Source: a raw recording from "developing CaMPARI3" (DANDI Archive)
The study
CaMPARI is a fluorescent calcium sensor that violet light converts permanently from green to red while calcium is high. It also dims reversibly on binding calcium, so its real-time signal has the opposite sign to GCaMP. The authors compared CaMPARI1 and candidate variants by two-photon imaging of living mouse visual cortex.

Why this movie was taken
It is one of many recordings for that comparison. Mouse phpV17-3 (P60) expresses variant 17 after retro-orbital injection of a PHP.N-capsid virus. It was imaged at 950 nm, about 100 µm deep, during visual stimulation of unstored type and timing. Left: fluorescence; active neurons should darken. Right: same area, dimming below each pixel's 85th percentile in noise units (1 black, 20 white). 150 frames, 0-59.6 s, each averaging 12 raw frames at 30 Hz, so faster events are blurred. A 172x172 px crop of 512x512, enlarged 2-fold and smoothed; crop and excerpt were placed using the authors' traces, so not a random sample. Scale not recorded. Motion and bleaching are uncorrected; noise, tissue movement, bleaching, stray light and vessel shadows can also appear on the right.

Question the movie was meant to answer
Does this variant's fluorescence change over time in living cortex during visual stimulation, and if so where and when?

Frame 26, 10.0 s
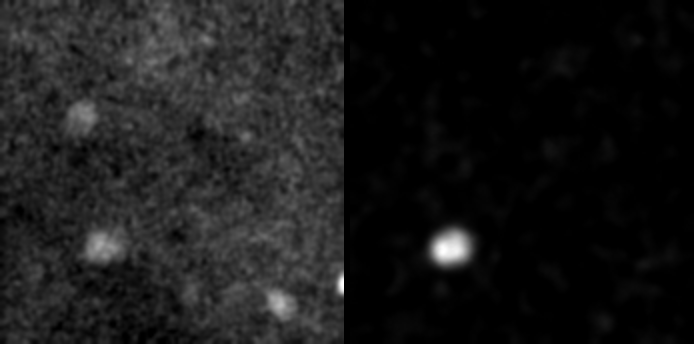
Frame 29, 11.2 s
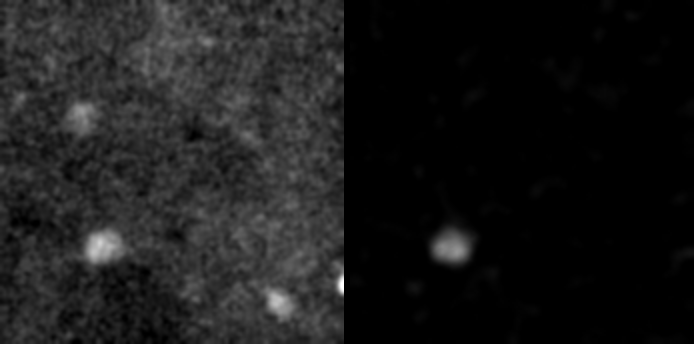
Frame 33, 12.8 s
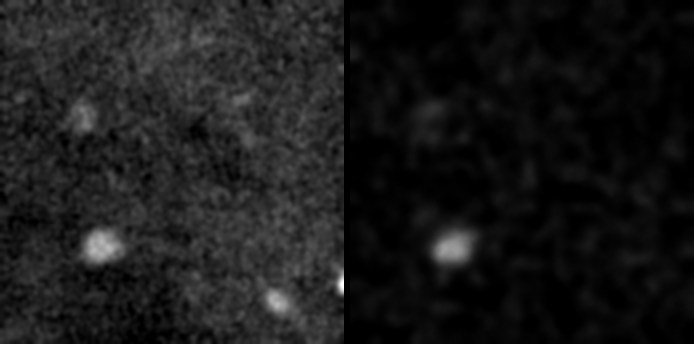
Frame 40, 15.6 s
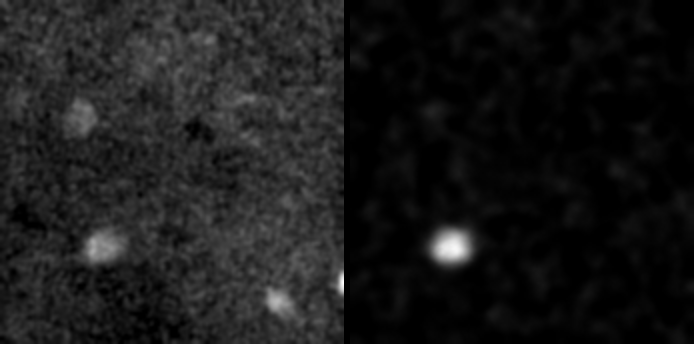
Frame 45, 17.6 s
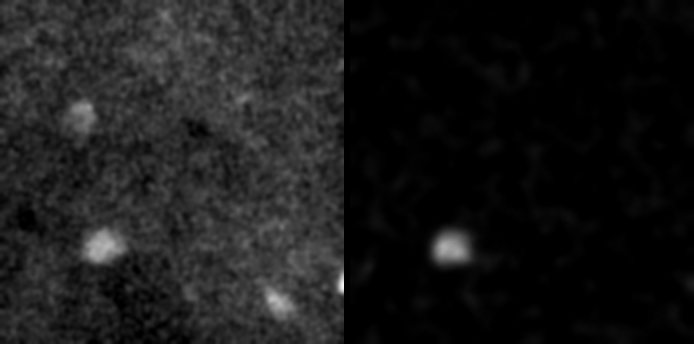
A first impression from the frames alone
Several 'off-beat' dimming bouts may be locked to the half-cycle, as stimulus-offset responses would be. The notes treat the later bouts as off the 8 s beat. If the neuropil onsets (about 4, 12, 20 and 28 s) mark stimulus onset and the schedule is 4 s on and 4 s off, offsets would fall at 8, 16, 24, 32 and 40 s. The notes and frames put renewed dimming soon after four of these: deepening after 8.4 s, a rise from 24.4 to 25.6 s, a rebound from 33.2 to 34.4 s, and a small dip from 40.4 to 41.6 s. The neuropil does not dim as strongly at these points, and it brightens during the last. This could be an OFF or grey-onset response. There are exceptions: 16 s falls in a decline, and the rise near 44 s starts before a beat. With few events and unstored timing, chance alignment is quite possible.

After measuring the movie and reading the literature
Neuron's off-beat dims: timing could be chance
One bright visual-cortex neuron dimmed clearly three times near the likely end of a visual pattern, but this is no more than chance could give in a one-minute clip, so a response to the pattern disappearing is not shown.

The decisive tests, folding all 40 cycles of the full recording and checking stimulus logs, could not be run. The tests that could be run do not establish an offset response.

The bright neuron dims by about 60% after 4 s and recovers over about 45 s, with further dims on top. The timing frame is reasonable. Neuropil starts dimming at 3.6, 11.2, 19.6, 27.2 and 35.6 s, and at the same phase in two other variant-17 recordings, one from this mouse and one from another. Papers apparently from the same group describe 4 s gratings and 4 s gray, 8 directions, 5 repeats: 320 s, matching the 321 s recording. Offsets near 8, 16, 24 s are therefore inferred, not recorded.

What is seen: clear dims near 3 of 7 half-cycles, at 24.0, 33.2 and 40.0 s (14-19 units; largest drop in 60 background discs, 14.0). The claimed deepening at 8.4 s and a possible event at 48 s are within noise. Nothing happens at 16 or 56 s, and a clear dim at 42.4 s fits neither beat.

Chance explains the alignment adequately. Three of eight clear dims near the half-cycle gives p = 0.20. Including small ones, 5 of 12 gives p = 0.06-0.07 at that fixed phase, but if the phase could have been chosen freely, 65% of shuffles do as well. On-beat windows also catch only 5 of 12, so the test has little power: this is absence of proof, not proof of absence.

Network fluctuations explain part. Soma dimming follows neuropil dimming by about half a second (r = 0.50), and the 33 s bout has a neuropil partner. Against that reading, the 24 and 40 s bouts survive its removal; they are largely this cell's own. Whether they are spontaneous or driven is untested.

Other cells give no support. Pooled half-cycle hits are 66 of 312 (21%, chance 20%) in 26 regions of five movies; 1 of 26 reaches 5 or more of 12, and 0 of 3 neighbours do. One dim cell in rec_15979773 ranks first at the half-cycle by mean rate, but with 2 of 12 hits. These regions are mostly faint, so they cannot exclude one OFF neuron.

Processing matters. Averaging 12 frames and smoothing over 0.4 s makes noise look like smooth bouts and blurs onsets; the excerpt was chosen for its clearest dip, which favours an active cell. Neither readily makes 14-19 unit drops, but they can make the small ones. Depth movement is uncorrected and untestable.

Verdict: a few real dims whose timing could be chance. Ordinary grating-driven and irregular activity (about 70%) is likelier than a true OFF response (about 18%). The nearest opened biology is post-flash reactivation in mouse V1 (PMC4537103); nothing established here is new.

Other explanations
1. True OFF or gray-onset response of this neuron: about 18%. For: 5 of 12 drops fall in the 1.6 s half-cycle window (p 0.073 binomial, 0.057 interval shuffle at that fixed window); 24 and 40 s are not shared by neuropil; an offset at these times is plausible. Against: two of those five drops are within noise; 3 of 8 at 14 units, p 0.20; with free choice of phase, shuffled intervals give a count of 5 or more 65% of the time; only 3 of 7 half-cycles; latencies 0-1.2 s; no repeat. The p of 0.010 drops on-beat bouts post hoc and is not used.
2. Delayed ON activity or afterdischarge with slow sensor recovery: about 7%. For: recovery takes about 45 s. Against: 24 and 40 s are sharp reversals of brightening.
3. Movement, bleaching or stray light: about 3%. Against: stable centroid, recovery, local effect. Movement in depth cannot be tested; unequal drops in the soma halves (11.6 and 27.0 at 24 s; 23.3 and 10.0 at 40 s) leave small internal movement possible.
4. A different hidden schedule: about 2%. Against: same neuropil phase in three recordings; 9640 frames at 30 Hz is 321 s, near 40 trials of 8 s.

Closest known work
Nearest opened, for the preparation: PMC9871923 (passages): CaMPARI1 in sedated mouse V1 dims during gratings; same sensor family and stimulus class; no OFF analysis in the passages read.
Nearest opened, for the biology: PMC4537103 (passages): awake mouse V1 late reactivation lasting about 2 s after a 50 ms grating flash, by patch clamp and calcium imaging; differs in brief flash and awake state.
PMC6202339 (passages): CaMPARI2, 950 nm, 4 s grating and 8 s blank; evoked responses.
PMC10570384 (passages): same lab, 4 s grating and 4 s gray with jGCaMP7s, and a PHP.N virus; supports the schedule.
PMC5519560 (passages): neuropil grating responses more reliable than somatic ones, coherent, more so under light anaesthesia; fits the neuropil beat.
PMC9072422 (abstract only): ON/OFF domains in mouse V1. PMC8057817 (abstract only): auditory cortical OFF responses.
Left as new: nothing established; only a possible OFF readout with this unpublished variant.

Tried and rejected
Tests needed but impossible here: folding the full 321 s recording and comparing stimulus logs.
Folding soma dimming rate on 8 s: half-cycle ranks 9th of 20 phases for the whole clip, 2nd after 22 s with 4-5 cycles. Period spectrum after 8 s: no peak at 8 s (0.46); largest at 7.0 and 9.0 s; 4.0 s (1.88) below 3.2 s (2.38). Neuropil: onset ranks 1st or 2nd in three recordings, so the fold detects real locking; half-cycle ranks 7th, 20th and 10th there.
Against my reading: in rec_15980002 neuropil half-cycle ranks 2nd (0.41 units/s, on a slow decline); in rec_15979773 a dim cell at (93,178) ranks 1st, even with the step at 22-34 s removed, though only 2 of its 12 largest drops are near the half-cycle; the second cell's rank of 2 falls to 14 without the step. I had first ascribed both to the step; that was wrong for the dim cell.
My first claim that the dims are over ten times noise is withdrawn. Later-starting clips were aligned by raw frame number, assuming a common stimulus start.

